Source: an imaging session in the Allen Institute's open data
# A motor cortex neuron that is slow to earn water after its neighbours surge

For half an hour, one neuron in a mouse's motor cortex controlled a water spout. It was an unusual member of its neighbourhood. It often became active at the instant the mouse began to lick, and of the 28 cells recorded it was the only one that did not rise and fall with the rest. When the others surged together, it went quiet for about four seconds. For most of the session, their activity just before a trial gave warning that the spout would be slow to come.

The neuron also changed. It acquired a sharp response to the start of the trial, and so did a neighbour that had no control over the spout. Yet the mouse never got faster, probably in part because the cell's fluorescence was fading away from a fixed threshold. In the last five minutes its activity flagged too, and performance broke down. All of this comes from one session in one mouse, and none of the proposed mechanisms was tested directly.

## The circuit and the task

The upper layers of motor cortex combine sensory input with signals about ongoing and planned movement. A brain–computer interface lets an experimenter declare one of their neurons to be the output and watch how the circuit adjusts. In other mice doing this task, the chosen cell, called the conditioned neuron, raised its activity within tens of trials while most surrounding cells changed little (Daie and colleagues, 2026, bioRxiv preprint).

Here, 28 hand-picked cells were imaged about 19 times a second, 125 micrometres deep in primary motor cortex, near the top of layer 2/3. The mouse, a head-fixed male of four and a half months whose earlier training is unknown, carried the red calcium indicator jRGECO1a under the Thy1 promoter, which mainly labels excitatory pyramidal neurons (Dana and colleagues, 2018, PLoS One). It also carried a genetic handle on noradrenaline neurons, but nothing here is taken as a measure of noradrenaline. Activity is given as the percentage by which fluorescence exceeded a cell's resting level at that time. The signals include some light from surrounding tissue.

Each trial began with the spout withdrawing 7 mm, followed 0.18 s later by a tone. Whenever the conditioned neuron's fluorescence exceeded a threshold, the spout stepped closer. If it arrived within 10 s, a lick released water. After two seconds for drinking, the neuron had to stay quiet for half a second before another trial could be prepared. The mouse earned water on 192 of 202 completed trials, and the spout typically took 3.1 s to arrive.

Three stretches, chosen after seeing the data, are compared below: 50 early trials (the first 8 minutes), 50 later trials (minutes 18 to 25) and the final 31.

## The conditioned neuron marks the start of licking

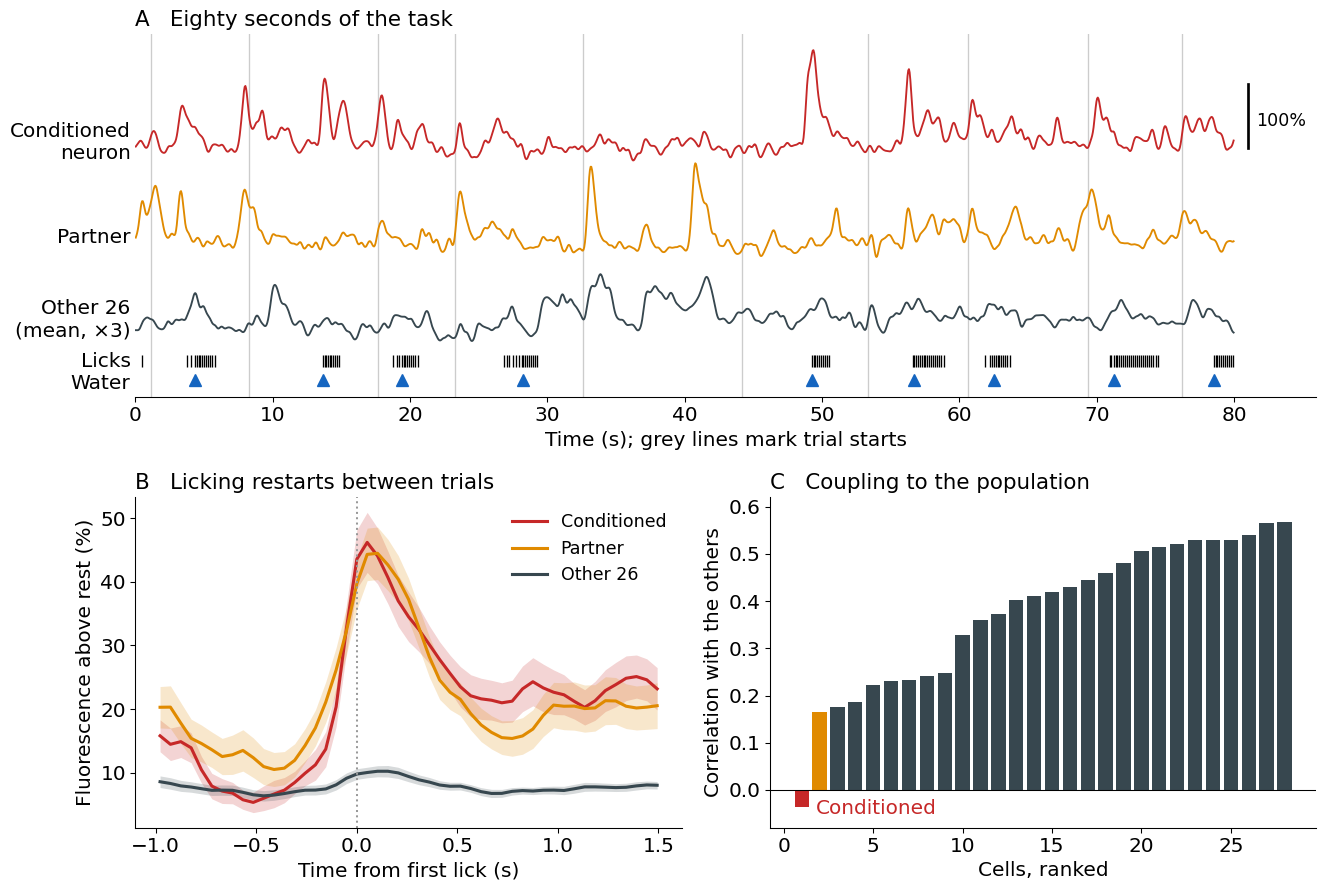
The conditioned neuron produced brief calcium transients, with about 12 large ones a minute (panel A). It was bound to be active just before reward, because its activity brought the spout. Its link to movement shows better between trials, when the spout stood still and the cell's activity could earn nothing.

On 73 occasions the mouse paused for at least a second after drinking and then began licking again. The neuron rose from 8% above rest to 37% around the first lick, the largest jump of any cell (panel B; shading around curves is the standard error). The rise was clear on two thirds of these occasions. It began within about a tenth of a second of tongue contact and had mostly passed half a second later. The response already reached 37% in the early trials, so it was not built up over the session.

The cell did not simply follow the tongue. One to two seconds after a reward, with the mouse still licking four or five times a second, it sat at 10%, below its session average of 16%. Nor was it a pure start signal, since restarts accounted for only about a quarter of its large transients between trials. It may take part in launching a mouth movement, or receive a copy of the command to do so.

One other cell, here called the partner, responded almost identically when licking restarted, rising from 12% to 38%. The two were not one cell seen twice. Their frame-to-frame noise was unrelated, and in the second before the spout arrived the conditioned neuron averaged 36% while the partner stayed near its usual level, at 16%.

The conditioned neuron was also the cell least tied to the local population (panel C). A typical cell's activity had a correlation of 0.42 with the average of the others, whereas the conditioned neuron's was −0.04. The partner's, at 0.17, was low but similar to that of several other cells. Shared background light inflates such correlations, but three other cells with equally strong signals of their own scored above 0.5. In rat motor cortex, the neurons most closely tied to body movement tend to be those least tied to the population (Kells and colleagues, 2019, Nature Communications). The conditioned neuron may be such a cell, although only licking was tracked here.

## When the neighbours surge, it falls quiet

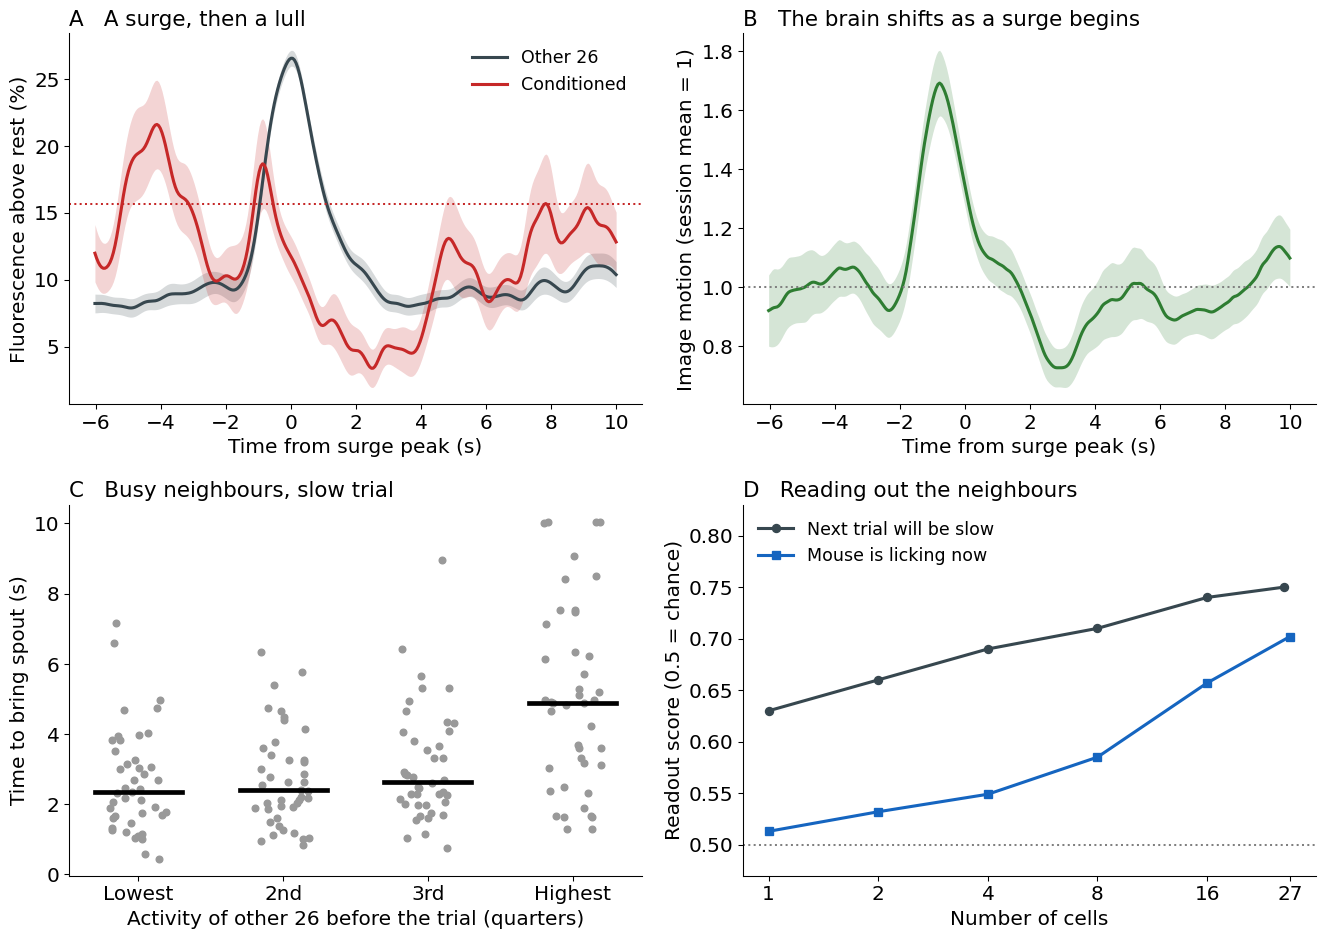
About twice a minute, the other 26 cells surged as a group. There were 54 such surges, each lasting two to three seconds. At the peak of a typical surge 13 of the 26 cells were clearly above their usual level, compared with two at an ordinary moment.

A lull in the conditioned neuron followed (panel A, where the dotted line is its session average). From one to five seconds after the peak it averaged 6% instead of 16%, and its large transients fell from 11.6 to 3.8 a minute. It was below its average after 48 of the 54 surges, where chance would give about 30. The partner joined the surge itself and then dropped as well, from its usual 14% to about 8%. No other cell fell by more than about three percentage points.

The rhythm of the task does not explain the lull. At matching moments in nearby trials, the conditioned neuron averaged 15%. Movement is a more serious rival, because image motion rose to about 1.7 times its usual rate as a surge began (panel B), and licking roughly halved afterwards. However, three quarters of the lull remained after allowing for licking and for brain position, measured once a second. The cell's dimmest moments also changed little, while its bright ones became rare. That looks more like missing spikes than a cell slipping out of focus.

The likeliest reading is that a surge accompanies a larger body movement, such as a shift of posture, which recruits much of the local network and interrupts the mouth behaviour that drives the pair. Local inhibitory neurons recruited by the surge could also suppress them. The lull lasts long enough to favour a change in what the animal is doing, but neither body movement nor inhibition was measured.

## A few neighbours predict a slow trial

The state of the neighbours mattered before a trial had even begun. When the 170 trials before the final stretch are divided into quarters by the neighbours' activity in the preceding second, the spout took a median of 2.3, 2.4, 2.6 and 4.9 s to arrive (panel C). Moderate activity made almost no difference, whereas in the busiest quarter the wait doubled. The rank correlation was 0.37, beyond anything produced by sliding the two series out of register. It held after allowing for licking, brain position, the previous trial and the conditioned neuron's own activity. A weaker warning was present two to three seconds ahead. In the final stretch, when most trials were slow, the correlation disappeared (0.05).

Few cells were needed to read this state (panel D). The score used here is the chance of correctly ranking a trial from the slowest quarter against a faster one, on trials the readout had not seen, so that 0.5 is guessing. One random neighbour scored 0.63, eight scored 0.71 and all 26 scored 0.75. Brain position alone scored 0.57. A plain average of the cells did as well as a tailored readout, as expected if they all carry one shared signal.

The same surge-and-lull sequence probably underlies this prediction. A trial that opens during a surge has to wait for the conditioned neuron to return. In other tasks, mice perform best when movement and arousal are moderate and steady (Hulsey and colleagues, 2024, Cell Reports). Something comparable may be at work here over seconds, in the one cell that determines success.

## The neighbours follow the reward cycle but report licking poorly

The population did more than surge. Of the 28 cells, 24 varied reliably around the time of reward, with peaks spread from 1.5 s before the water to 2.4 s after it. Their order was similar in odd and even trials (rank correlation 0.70). The conditioned neuron peaked about 0.4 s before the water, and the two most strongly modulated neighbours peaked 0.3 and 0.6 s after it. The end of licking had its own signature: across 180 bouts that ended with the spout still in reach, a few cells became more active and a few less.

Most of these modulations were small, under 10 percentage points, and they gave a poor moment-to-moment account of the tongue. Asked whether the mouse was licking in a given half second, one random neighbour scored 0.51, eight scored 0.59 and all 27 scored 0.70 (panel D above). Brain position alone did better, at 0.75, because the brain shifts when the mouse licks. With that contribution removed, the cells scored 0.63, still above chance. They probably mark different phases of approaching, drinking and stopping, so no small group says simply whether licking is under way. Some of the weakest modulations may be motion artefacts or background light.

## Two cells acquire a response to the start of the trial

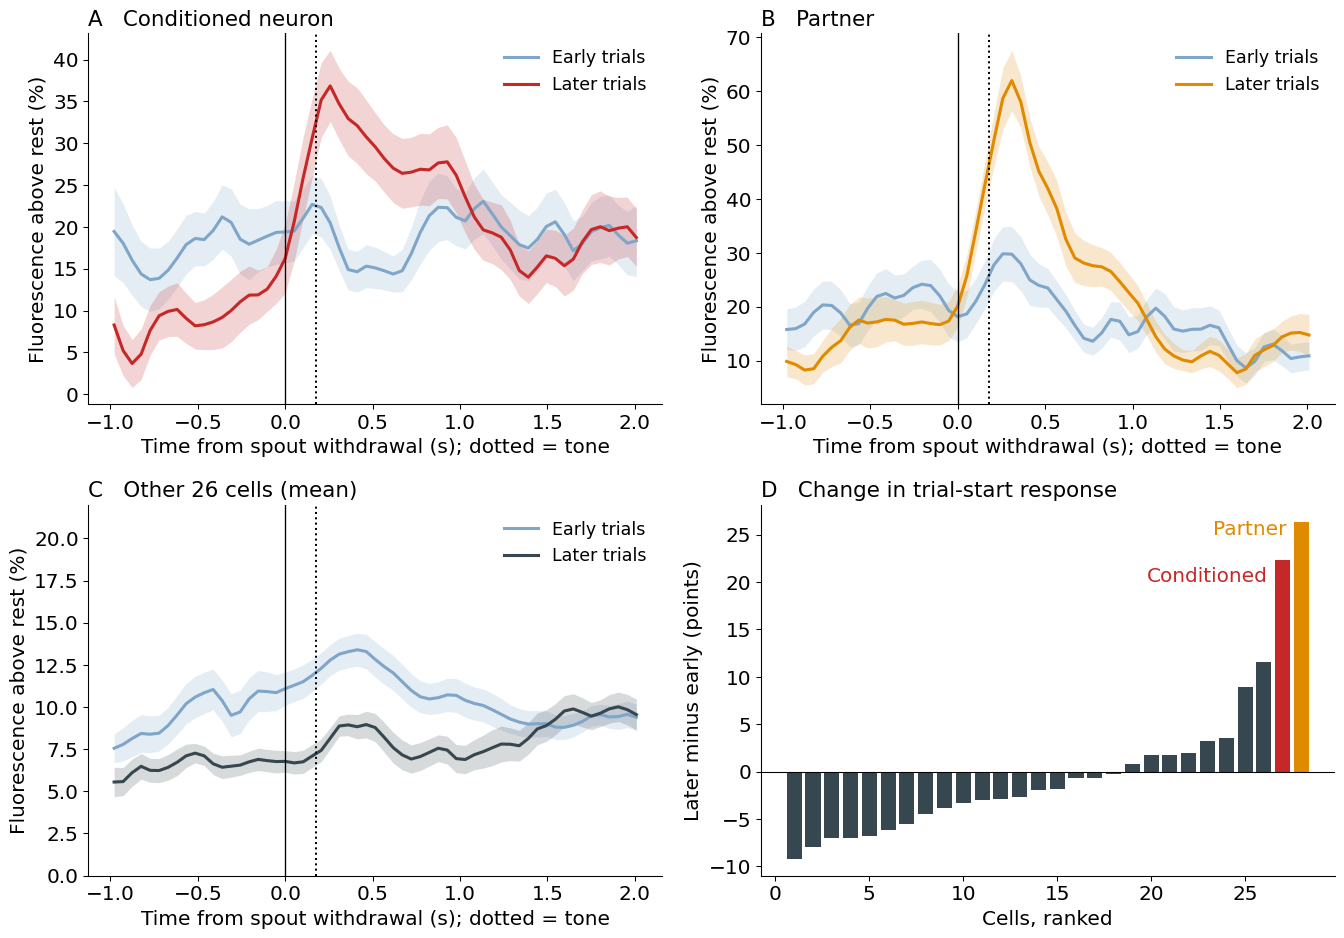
In early trials the conditioned neuron showed no average response to the trial's start. In later trials it jumped by 22 percentage points, comparing the period 0.1 to 0.7 s after the spout withdrew with the moments before (panel A). Most of the growth came after about trial 110. Its average activity across all moments did not change, at 17% in both stretches. What changed was when it was active.

The partner changed even more, from 4 points to 30, although it had no influence on the spout (panel B). The other 26 cells went from an average of 3 points to 1.5 (panel C). Two of them grew reliably, by 12 and 9 points, and six declined reliably (panel D). The change was therefore concentrated in a few cells, but it did not single out the rewarded one. The two largest gains belonged to the two cells that responded most when licking restarted.

The response began about 0.1 s after the spout started to withdraw and was well under way by the time of the tone. Timing is uncertain by about a tenth of a second, but the sound or touch of the departing spout is the more likely trigger. One guess is that withdrawal came to provoke a reach of the tongue or jaw, which would go undetected with the spout out of range. A strengthened input shared by the pair would produce the same result.

There are reasons not to call this synaptic learning. About 9 of the conditioned neuron's 22 points came from its being quieter before the trial. The mouse was still licking shortly before 39 of the 50 early trials, but before only 15 of the later ones, and a cell that marks the start of a movement may respond best from stillness. Among trials with no such licking, the response still grew, from 5 points to 27. Allowing for licking and the neighbours' state left about 70% of the upward trend. Allowing also for the wait between trials and for brain position, which drifted along with time, left under half in both cells, and that remainder was not statistically secure. The new timing is clear, but its cause is not.

The result also differs from the typical one in the Daie study, where the conditioned neuron gained mainly just before reward and very little early in the trial. This neuron did gain before the spout's arrival too, from 27% to 43%. A fading cell must do that to cross the threshold at all, so that gain is weak evidence of learning.

## The previous trial leaves a short trace

Slow trials tended to come in pairs. Before the final stretch, the spout took a median of 3.7 s after a trial from the slowest quarter and 2.5 s after any other. The correlation between consecutive trials was 0.28, and between trials two apart it was only 0.04. This suggests a passing state that can spill into the next trial and then clears.

The partner may also be sensitive to failure. After the nine trials that timed out, its response to the next start was only 2 points, against 26 after rewarded trials in the same part of the session and 29 after very slow rewarded ones. The gap narrowed to about 17 points, and could be chance, after allowing for time in the session, licking and the neighbours' state. The conditioned neuron showed no reliable difference.

The tone was the same after success and failure, but after a timeout the next trial came sooner and the spout left from partway along its track. The partner may therefore respond to a spout leaving the mouth, or depend on the mouse having just drunk. Nine trials cannot separate these possibilities.

## A fading signal raised the bar, then the neuron flagged

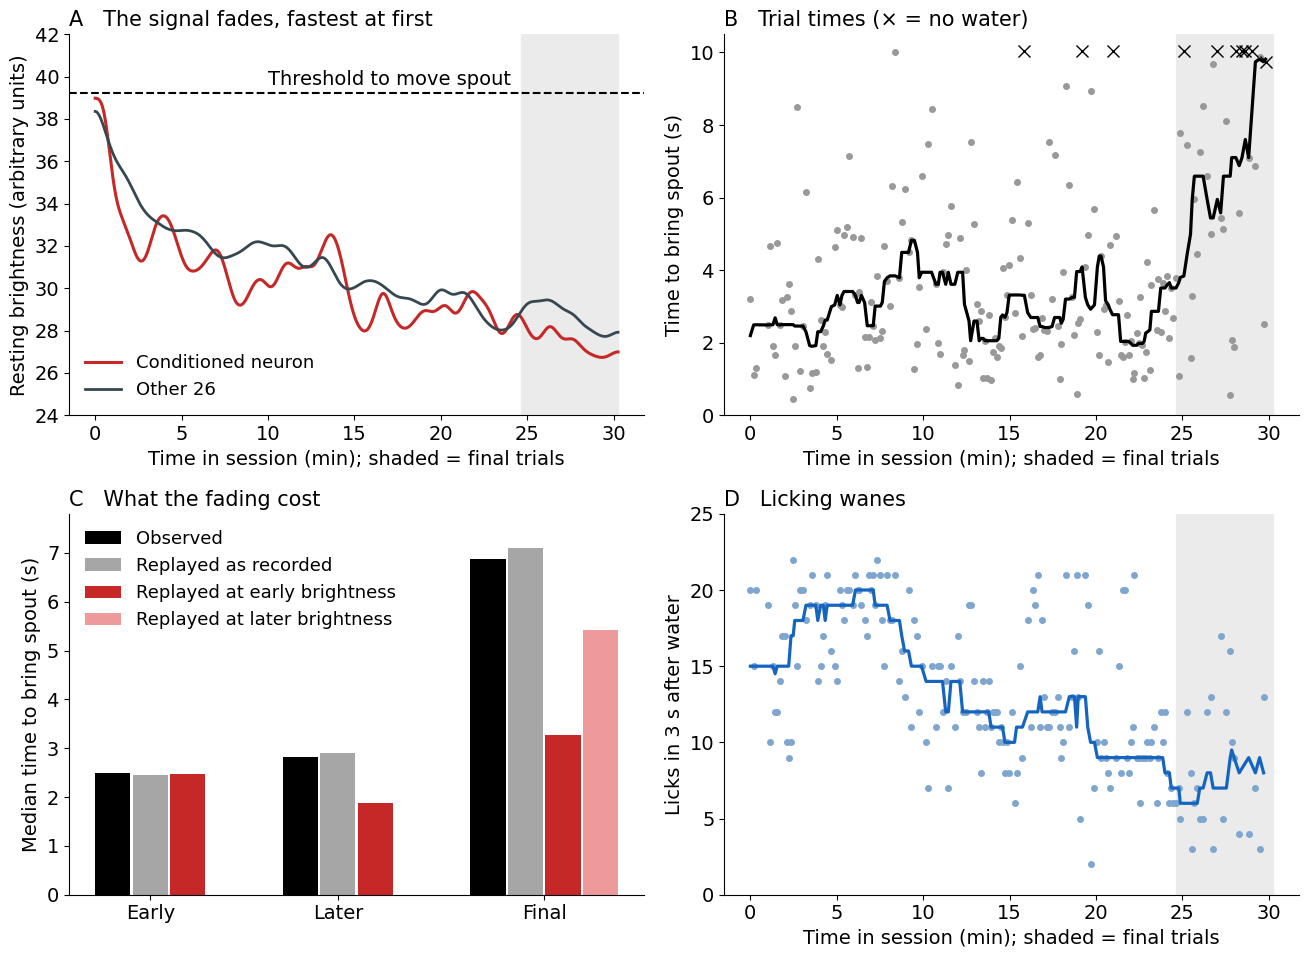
Every cell dimmed. Between the first and last three minutes, resting fluorescence fell by a median of 21%, with a range of 14 to 26% (panel A). Bleaching of the indicator is the probable cause, perhaps with a small drift in focus. The threshold stayed fixed. To move the spout, the conditioned neuron had to exceed its resting level by 19% in early trials, 35% in later trials and 42% in the final stretch.

The early bar was so low that imaging noise often crossed it. Recorded activity can be replayed through a model of the spout, which matched real trial times to a median of 0.2 s. At the same brightness, a typical neighbour would have brought the spout on every early trial, in about 4.4 s. Early success is therefore little evidence of deliberate control.

Performance held for 25 minutes, with medians of 2.5 s early and 2.8 s later (panel B). With brightness kept at its early level, later trials would have taken about 1.9 s (panel C). Different ways of correcting the fade gave 1.6 to 2.3 s, and the smaller gains were not reliable. The neuron may have improved modestly while the task grew harder.

In the final stretch performance broke down. The median rose to 6.9 s, and 7 of 31 trials went unrewarded, compared with 3 of the previous 171. At its early brightness the cell would still have brought the spout in 3 to 4 s, so fading had used up its margin. But it dimmed by only another 5% between the later and final stretches, and with that last loss undone the median would still have been at least 5.4 s. Most of the abrupt slowdown thus came from a change in the neuron's activity. It kept much of its start response, at 16 points, but its activity one to three seconds into the trial halved, from 19% to 10%. Meanwhile one of the surge cells became much more active at trial onset, going from 14% to 34%.

The animal was changing too. Licks in the three seconds after water fell from 19 early to 9 later and 7 at the end (panel D), as expected from waning thirst. The mouse took more than half a second to collect 7 of its last 24 rewards, compared with 2 of the previous 168.

A plausible guess is that these effects fed on each other. A dimmer cell brings the spout more slowly, a distant spout invites fewer attempts to lick, and a neuron that marks those attempts then has less reason to fire. On this reading, the interface was harnessing a cell's existing role in starting a movement, and it worked for as long as the mouse was eager to make that movement and the cell was bright enough to be seen.

